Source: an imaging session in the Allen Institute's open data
# One picture, different cells: eye position selects responders in upper visual cortex, and stopping to drink mutes them

A mouse watches the same photograph flash again and again. One neuron in its primary visual cortex ignores it. Then the eye jumps sideways, and the neuron answers seven flashes in a row. The eye jumps back, the neuron falls silent, and another takes over. The picture has not changed.

That episode captures much of this patch of cortex. Its excitatory cells know their pictures well: the responsive ones mostly prefer one of eight and keep that preference for an hour. But for about half of them, answering a given flash depends on where the eye points, and nearly all fade when the animal stops to drink. When it abandons its task altogether, they go on reporting the pictures.

## The circuit and the experiment

Excitatory neurons in layer 2/3 of primary visual cortex combine input from layer 4, from their neighbours and from higher areas, and send the result onward through the cortex. Each is driven by a limited region of the retina, its receptive field. Local inhibitory cells keep most of them quiet most of the time.

The Allen Institute imaged 94 of these neurons, 171 µm below the surface, about eleven times a second in one five-month-old male mouse. The cells carried the calcium indicator GCaMP6f. "Activity" here means calcium events, which report bursts better than single spikes; response sizes of individual cells are rises in fluorescence.

The head-fixed mouse ran on a disc while pictures appeared for 250 ms, separated by 500 ms of grey. Licking when the picture changed earned water. Occasionally a flash was omitted. The eight pictures were thoroughly familiar from 34 earlier sessions. Five minutes of grey came before and after the hour-long task, and ten repeats of a 30-second film ended the session.

This mouse was a runner, moving during 87% of flashes. For 46 minutes it reported 84% of changes, typically licking after 400 ms, and licked on only 4 of 27 trials with a sham change, although premature licks cut short about half of all trials. Then it quit. All measurements below come from this one session; other work is cited as such.

## A small cast carries the familiar pictures

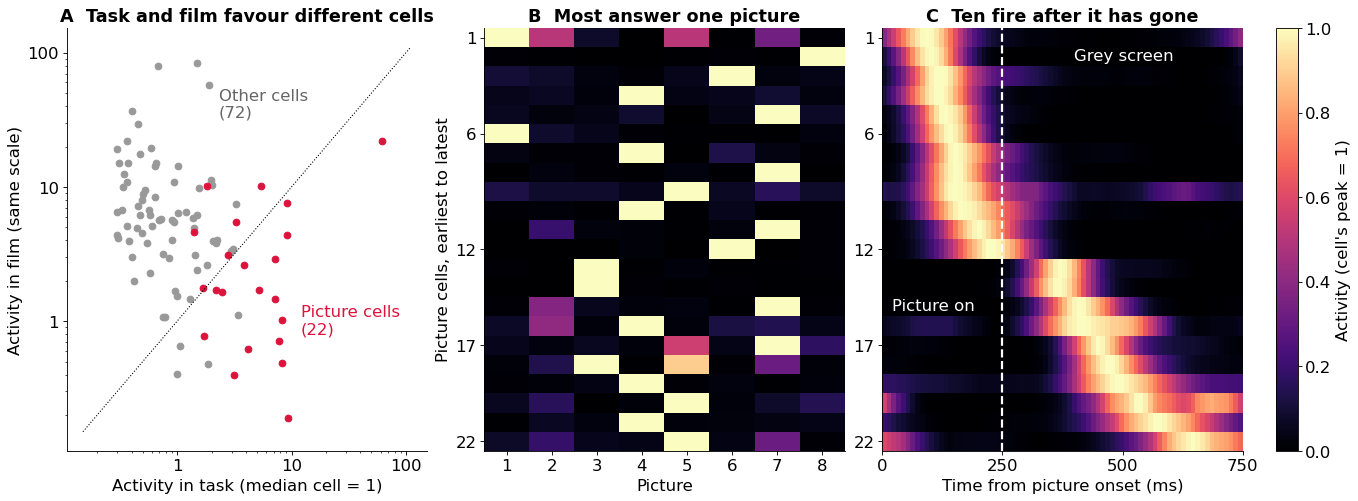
The median cell produced 0.7 events per minute during the task, hardly more than its 0.6 in front of a blank screen. An average flash and the gap after it activated 1.5 of the 94 cells.

Fifty cells showed some statistically detectable picture preference, but in only 22 did the picture account for even 2% of flash-to-flash variation. I call these picture cells. They were sharply selective (panel B): the second-best picture typically drew 9% of the response to the best. They were also unreliable, with the median cell producing an event on 18% of its preferred flashes and the best on 53%. Even so, their fluorescence identified the picture on 70% of held-out flashes, where chance is 12.5%. The other 72 cells together managed about a quarter.

Most of those quiet cells could see. Fifty of the 72 followed the film repeatably, and the group's median activity was eight times higher than in the task (panel A). Picture cells went the other way, falling to about half. Selection exaggerates this split, because the groups were defined by their task responses and a cell had to be active at some point to be detected at all. Across all 94 cells, the median rise was fivefold.

The film offers more varied images, but even eight random moments from it reliably recruited about 13 cells, against five for the eight pictures. Repetition accounts for about half of that gap: counting only their first flashes after a change, the pictures recruited nine.

Other work shows that familiar pictures recruit fewer excitatory cells than novel ones in this task (Garrett et al., 2020, eLife), and that responsiveness is lowest in the most superficial layers (O'Herron et al., 2020, eNeuro). Both probably contribute here. The film also moves and has no blank gaps, so its advantage cannot be credited to familiarity alone.

## Nearly half the picture cells fire after the picture has gone

Twelve picture cells peaked while the picture was on, 90–230 ms after onset. The other ten peaked at 370–650 ms, when the screen was already grey (panel C above). This was a stable property of each cell: all 22 stayed in the same group in both halves of the session, and peak times typically agreed within a small fraction of an imaging frame.

The late cells were specific about what had just vanished. On their own they identified the picture on 45% of flashes, compared with 54% for the early cells. All three cells that preferred the third picture were late cells. A census taken only while pictures were on screen would have missed much of this patch's code.

The likeliest mechanism is an offset response. Replacing a picture with grey brightens its dark regions and darkens its bright ones, which is a new, picture-specific stimulus. Rebound from inhibition could add to it. Because every flash lasted equally long, a response to offset cannot be distinguished from a very delayed response to onset. Either way, these cells peak around or after the typical lick, too late to have triggered it.

## Eye position decides which cells answer

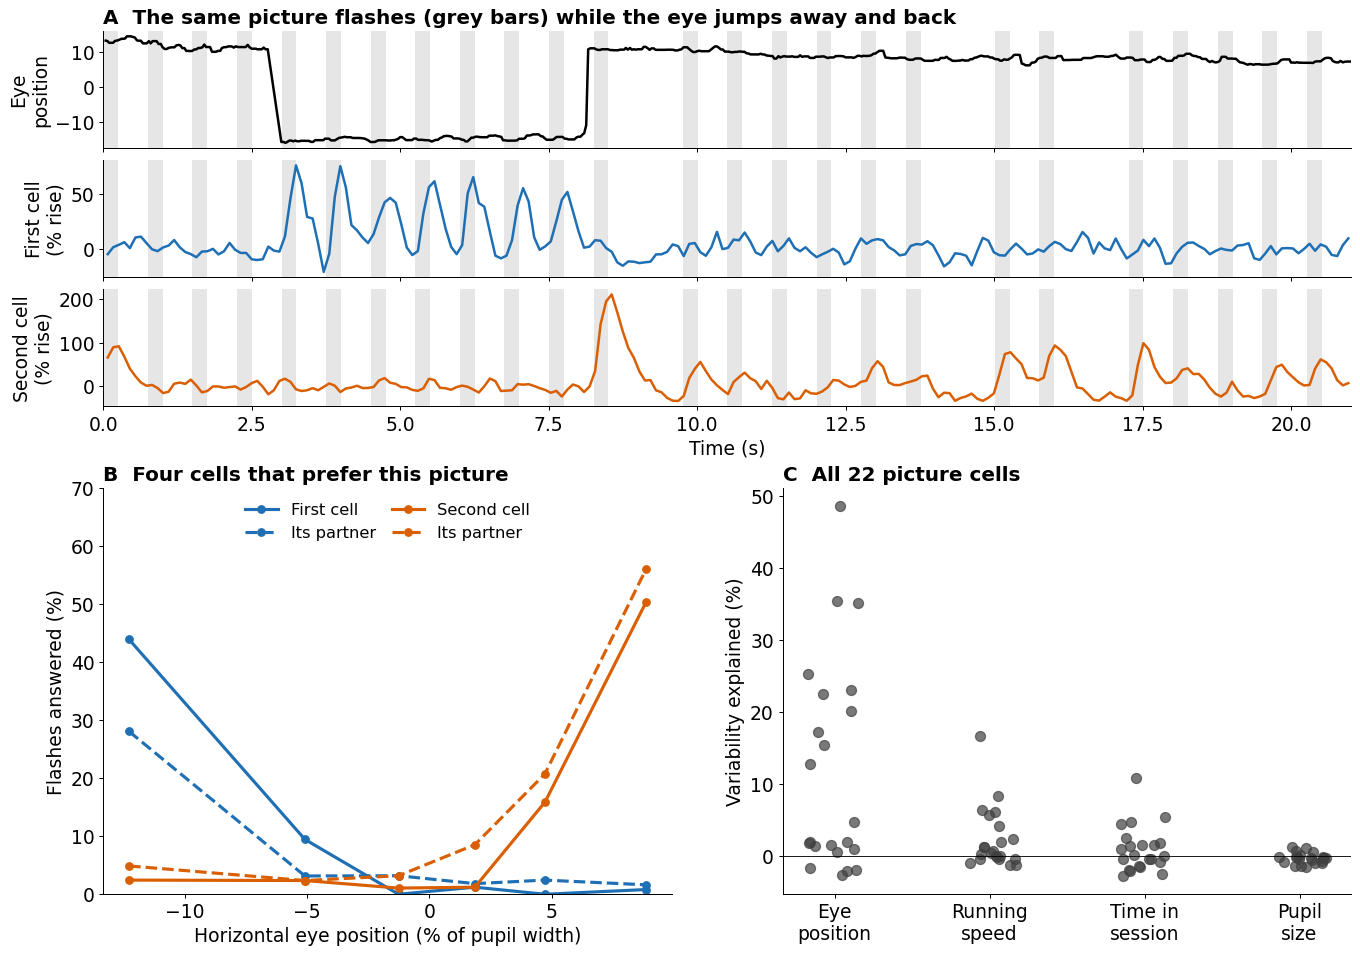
The eye made about four distinct horizontal jumps a minute and drifted between them. The movements were modest: 90% of positions lay within a span of about a fifth of the pupil's width.

Yet they switched cells on and off. Panel A shows a particularly clear episode. Its first jump came just as the mouse finished a drink and set off again, but the cells also swapped at the second, with running before and after it. Panel B covers the whole hour. With the eye far to one side, the first cell answered 44% of flashes of its picture; far to the other, 1%. The second cell preferred the same picture and did the reverse, 2% against 50%. Each had a distant partner, about 160 and 330 µm away respectively, with the same picture and gaze preference. One photograph thus had two nearly exclusive pairs of responders, alongside two more cells that cared little about gaze.

Eye position mattered significantly in 13 of the 22 picture cells. In ten it explained 13–49% of the variation in response to the preferred picture, measured on held-out flashes after allowing for running, licking, pupil size, repetition and elapsed time (panel C). Eight of those ten were early cells. Running speed passed 10% in one cell, and pupil size in none.

Slow changes of state cannot explain this, because the switch happened from one flash to the next. Across 144 gaze shifts, the responses of those ten cells changed by about the amount predicted from their behaviour at other times (correlation 0.66), and the match was as good when the mouse was running throughout. Allowing for brain motion left the dependence unchanged, and it was essentially absent for the pictures a cell did not prefer.

The probable mechanism is simple geometry. Turning the eye slides a different part of the photograph into each receptive field. In a cell that rarely reaches threshold, a modest change in input becomes an all-or-none change in output. Receptive fields were not mapped, so a direct eye-position signal remains possible. Head-fixed mice are known to make saccades together with attempted head turns (Zahler et al., 2021, eLife), so such shifts are an ordinary part of their vision.

Gaze did not explain everything. Correlations between partners fell only from 0.63 and 0.68 to 0.48 and 0.46 once it was accounted for. And the population was more tolerant than its most sensitive members: a readout trained on one half of the gaze range lost 6–9 percentage points on the other half, and about 15 between the outermost fifths. The working mouse detected 87%, 85% and 80% of changes across the three thirds of its gaze range. Recognition that survives eye movements presumably comes from pooling many such cells.

## Stopping to drink turns the picture cells down

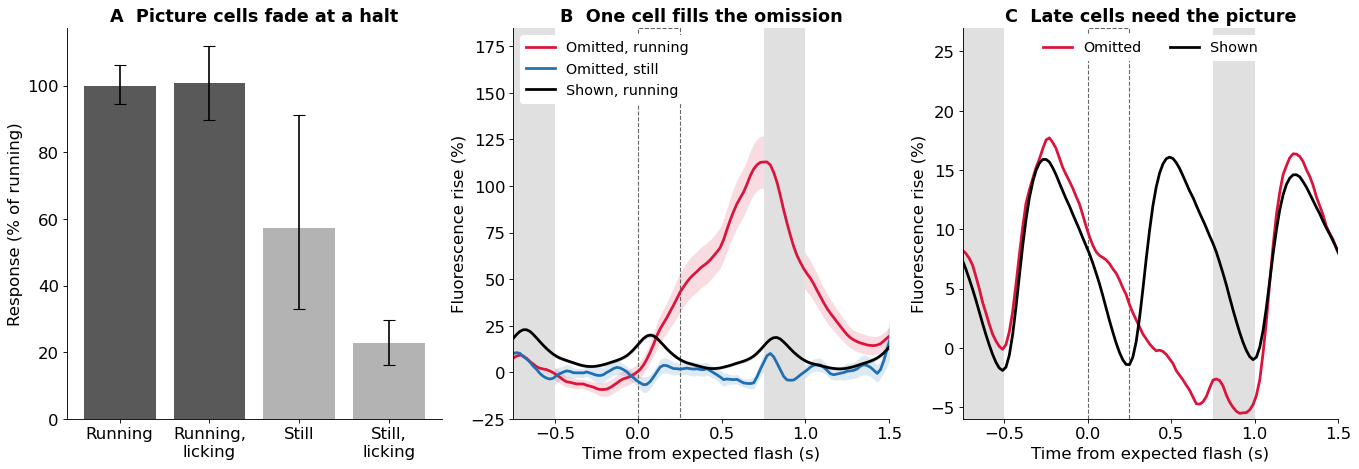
When the mouse stood still, picture cells gave only 27% of their running response (95% interval 20–35%). Twenty of the 22 were weaker, 16 by more than half, and picture identification dropped from 75% to 37%. Slow running already supported 92% of the full response.

Most halts were for drinking, which complicates the reading (panel A). Licking alone made little difference: responses during licking on the run were 101% of normal. Stillness without licking gave 57%, but that rests on just 43 flashes and was not significant when counted in events. Stillness with licking gave 23%.

The deepest drop came with the water. In halts within three seconds of a reward, responses fell to 14%. Other halts left 74% (interval 51–105%), and only the sustained ones, about 20 episodes, brought a clear fall, to 36%. Conversely, flashes just after a reward drew about half the usual response even when the mouse kept moving slowly.

Adaptation to a recently changed picture was not the cause. The two flashes following a rewarded change evoked 23% of the running response, whereas the same two flashes after a missed change evoked 114%. The eyelids stayed equally open. Drinking shifted the brain about 3 µm sideways, but similar shifts at other times left responses largely intact.

Individual cells differed. With gaze, licking and time accounted for, eight retained a clear dependence on speed, most of them responding more at higher speeds.

Locomotion is known to raise visual responses in these neurons. One proposed route runs through VIP interneurons, which inhibit other inhibitory cells, although recordings show that this account is incomplete (Pakan et al., 2016, eLife). Losing that boost probably explains part of the drop, and reward or its consumption seems to add its own suppression. In this animal, success briefly muted the cells representing the picture.

## One neuron supplies most of the omission response

On the 175 occasions when a flash was left out, summed activity was twice that evoked by the preceding flash. That looks like a population signalling surprise. But no more cells were active than usual, and the large events of one neuron, itself a picture cell, supplied 76% of the sum. Without that cell, activity fell to 57% of the preceding flash. Only three other cells showed a significant increase.

The dominant cell began climbing toward the end of ordinary grey gaps, and seven of the eight pictures cut the climb short; the remaining one excited it. When no picture came, it kept climbing until the next flash, by which time its fluorescence had roughly doubled (panel B above, which leaves out its preferred picture). It was active in 92 of 144 omissions during running and none of 21 during halts, most of which were for drinking.

It was also the most active cell during the long blank periods, when no flash was due. Two of the three weaker omission cells were in the top five there too. These look like cells that favour a grey screen and are held down by pictures. Simple release is not the whole story, however: the dominant cell's omission activity was about four times its blank-screen average and depended on which picture came before, suggesting a rebound.

Most late picture cells did not fill in the missing flash. Eight of the ten lost at least three quarters of their response when their picture was omitted (panel C shows the mean of all ten). They need the picture itself, and its rhythm is not enough. The two that peaked latest kept firing through the grey, and one of them is among the weaker omission cells.

Electrical recordings in this task likewise find visual cortical firing that ramps through omissions without a distinct response at the expected time (Nitzan and Buzsáki, 2025, Science Advances). VIP interneurons ramp in the same way with familiar pictures (Garrett et al., 2020). My guess is that they release the dominant neuron from inhibition, which could also explain its silence during halts.

## A change doubles the early response

As is standard in this task, the first flash of a new picture drove more activity than later repeats: 2.0 times as much while the picture was on (interval 1.7–2.3), also when only running flashes were compared. Six picture cells significantly favoured the first flash, and three favoured repeats. The most extreme answered 59% of first flashes and 4% of later ones. Picture-specific adaptation, for example depression of recently used synapses, is the probable cause.

The advantage was 2.4-fold for detected changes and 1.3-fold for changes ignored after the mouse quit. That shrinkage came partly from stronger responses to repeats late in the session. The change response itself was 1.3 times larger on detected trials, which was not significant, so these cells offer no firm evidence of a decision signal.

## The mouse quits, but the picture code holds

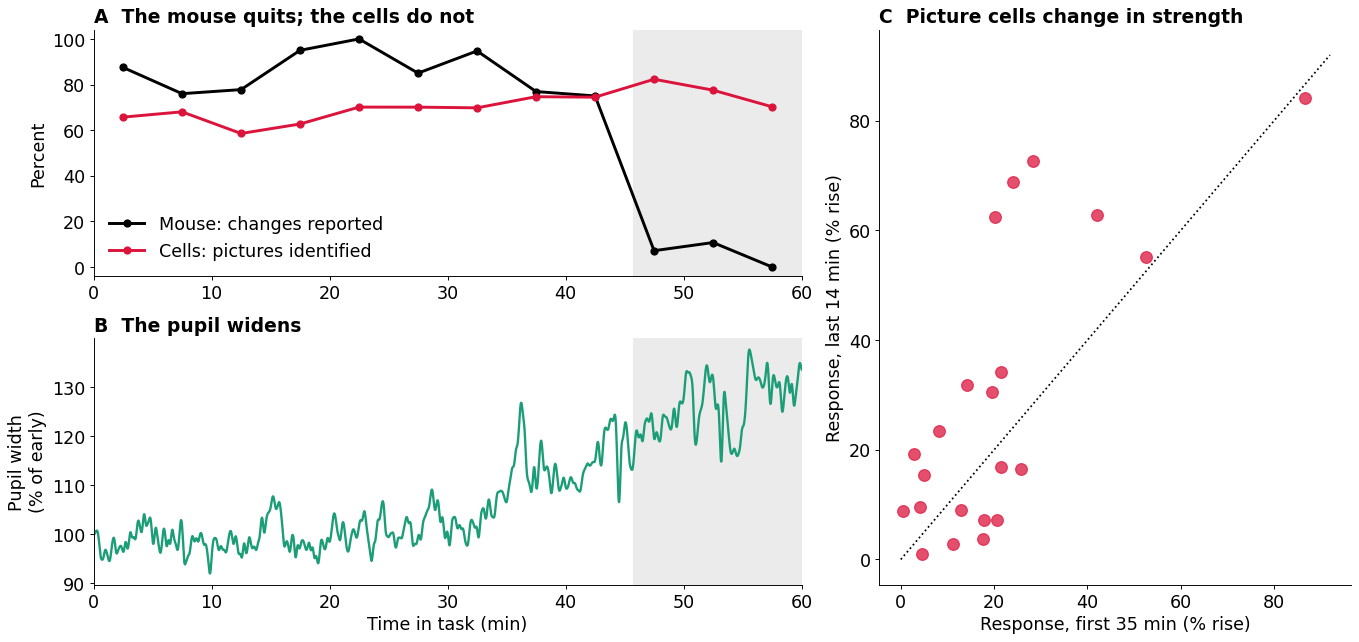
After drinking about 1.1 ml, the mouse reported only 3 of the last 84 changes. It showed no sign of drowsiness. It ran as fast as it had between licking bouts earlier, about 24 cm/s, and its pupil was 26% wider than in the first 35 minutes. The widening began roughly ten minutes before it quit. Other work finds that mice disengage at high as well as low arousal (Hulsey et al., 2024, Cell Reports); satiety is the obvious guess here.

The cortex kept reporting the pictures. Identification rose from 66% in the first 35 minutes to 76% after quitting, or from 72% to 79% counting only running without licking. The gain during running was already in place in the last ten minutes of work, so quitting itself changed little. Preferences were firm: of 21 cells selected for their tuning in the first half alone, 20 preferred the same picture in the second half.

Strength was much less stable (panel C). Nine picture cells more than doubled their response and five fell below half, although only six increases and two decreases were individually significant. With gaze held to a narrow range, one cell's response grew from a 22% rise in fluorescence to 33%, 55% and finally 79% across successive parts of the hour. Its growth began well before the mouse quit.

Rising arousal could have redistributed gain among the cells, but the session cannot establish that. The tissue slid steadily sideways over the same hour, by about 40 µm, and any accompanying change of focus would strengthen some cells and weaken others. Changes in resting brightness did not predict which cells gained, which argues somewhat against a focus artefact. On the other hand, pupil size predicted no cell's response reliably once elapsed time was allowed for. The safe conclusion is that picture information remained available here after the mouse stopped using it.

## What this patch of cortex does

These neurons send onward a sparse, picture-specific report, first while an image is on the screen and again after it has gone. The early part especially is tied to the eye's position, and the whole report fades when the animal stops to drink. Its main features belong to the cells themselves: in nearly all picture cells, the surrounding tissue's response was less than a fifth of the cell's own.

The evidence is one plane in one mouse, with several findings resting on a handful of neurons, and no inhibitory cell was recorded. Within those limits, in about half the picture cells a good part of what looks like unreliability is a faithful response to something the experimenter did not hold fixed: where the mouse was looking.

